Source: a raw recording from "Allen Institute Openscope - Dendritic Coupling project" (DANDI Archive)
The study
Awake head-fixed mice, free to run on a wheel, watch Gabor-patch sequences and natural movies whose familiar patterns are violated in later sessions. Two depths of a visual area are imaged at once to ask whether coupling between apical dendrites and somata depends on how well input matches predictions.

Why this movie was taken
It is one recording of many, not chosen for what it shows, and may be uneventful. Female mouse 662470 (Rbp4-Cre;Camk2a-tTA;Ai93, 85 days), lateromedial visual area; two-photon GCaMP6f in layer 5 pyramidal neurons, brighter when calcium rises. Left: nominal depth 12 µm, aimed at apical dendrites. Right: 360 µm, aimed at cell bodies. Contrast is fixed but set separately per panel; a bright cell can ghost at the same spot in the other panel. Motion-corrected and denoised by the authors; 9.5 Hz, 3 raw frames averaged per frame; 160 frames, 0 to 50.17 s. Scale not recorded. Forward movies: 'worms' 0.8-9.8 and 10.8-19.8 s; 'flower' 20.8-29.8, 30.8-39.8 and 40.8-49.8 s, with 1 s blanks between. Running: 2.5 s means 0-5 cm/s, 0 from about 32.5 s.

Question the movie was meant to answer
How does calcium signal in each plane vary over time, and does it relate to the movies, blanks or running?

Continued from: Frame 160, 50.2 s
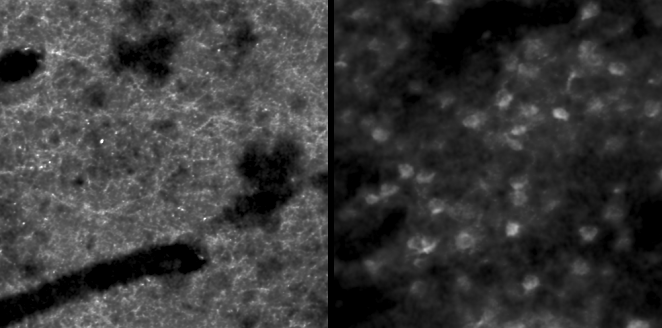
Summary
Layer 5 pyramidal neurons receive largely long-range and feedback input on their apical tufts and more local and feedforward drive near their somata. In other work, back-propagating spikes and dendritic calcium spikes link the two compartments. Here both compartments stayed mostly near baseline, interrupted by brief, selective bursts. One tuft branch flared alone at 0.9-1.3 s. Scattered branches and a few somata then rose together at 6.6, 10.1-10.4, 14.5 and 19.2 s, while most neighbouring cells barely changed. The broadest tuft events came during the first "flower", at 23.3 and then 26.8-27.1 s, and activity passed to other dendrites at 28.1-28.4 and 29.3 s. Later bursts (32.2, 39.1, 48.6 s) were sparser. Certain branches returned with certain somata, so several tuft-soma pairs can be proposed. Tuft calcium usually collapsed within about a second, while strongly active somata often recovered more slowly, probably from longer firing or slower clearance. A slow background change, rising to about 10 s and lower after 43 s, was shared by both planes and the vessels, so it is not evidence of local calcium.

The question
The movie answers this partly. It shows clearly that calcium varies in sparse transients, often in both planes together (6.6, 19.2, 23.3, 26.8, 39.1 s) but sometimes in somata with little tuft signal (5.7, 30.9, 34.7 s). It does not establish a relation to the movies: the first branches of the post-"worms" burst peaked within the frame in which the movie ended, the burst did not recur at 20 or 50.2 s, and the broad event 2.2-2.5 s into the first "flower" was absent at 33.1 and 43.0-43.3 s. Bursts came 7-9 s into all three "flower" showings, but mostly in different cells; one left-edge soma repeated in two, at slightly different times. After running stopped, the active area fell about ninefold among the tufts and threefold among the somata, yet bursts continued (39.1, 48.6 s), and before the stop activity did not follow speed. With a single stop, confounded with repetition, running's effect remains unresolved.

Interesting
1. Some tuft branches and somata fired as repeated pairs. One branch set lit only at 10.1-10.7 and 31.9-32.5 s, each time with the same upper right soma; branches below the long vessel lit with the lower-right-edge soma at 10.1, 19.2 and 28.4 s; and a short branch below the same vessel lit with a blurred lower-right soma at 6.3, 13.6 and 23.0 s. These branches lie away from the soma positions, so they are not ghosts. Each pair is probably one neuron, though reliably co-active neighbours are possible. Confidence is high for the first pair's co-activity and moderate for shared identity. Tracing trunks between planes or sparse labelling would test it.

2. Tuft calcium visibly preceded somatic bursts by about one frame at 26.5-26.8 and 27.8-28.1 s, but the leading branches were mostly not those that recur with the somata. Branches and somata in the proposed pairs rose in nearly the same frame. I am confident of the order and doubt that it shows tuft spikes driving firing. Faster imaging and silencing of tufts would test it.

3. One branch beside the right-hand vessel fired alone (0.9-1.3 s), joined a wider burst (6.9 s) and outlasted another (10.4-11.4 s). In primary visual cortex branch-specific tuft events are rare (PMC6974354), so it is more probably the only visible branch of a neuron whose soma is out of view than a locally active branch. Confidence in the repeat is high, in its origin moderate. Whole-tuft imaging of sparsely labelled cells would decide.

4. A cluster of puncta at the left of the tuft plane brightened at 0.0, 6.9, 30.0, 43.2 and 48.6 s, each time with a soma cut off by the top edge of the deep plane. The puncta are probably pieces of that neuron's tuft, rather than boutons or independently driven spines. Confidence is moderate; a structural marker would settle it.

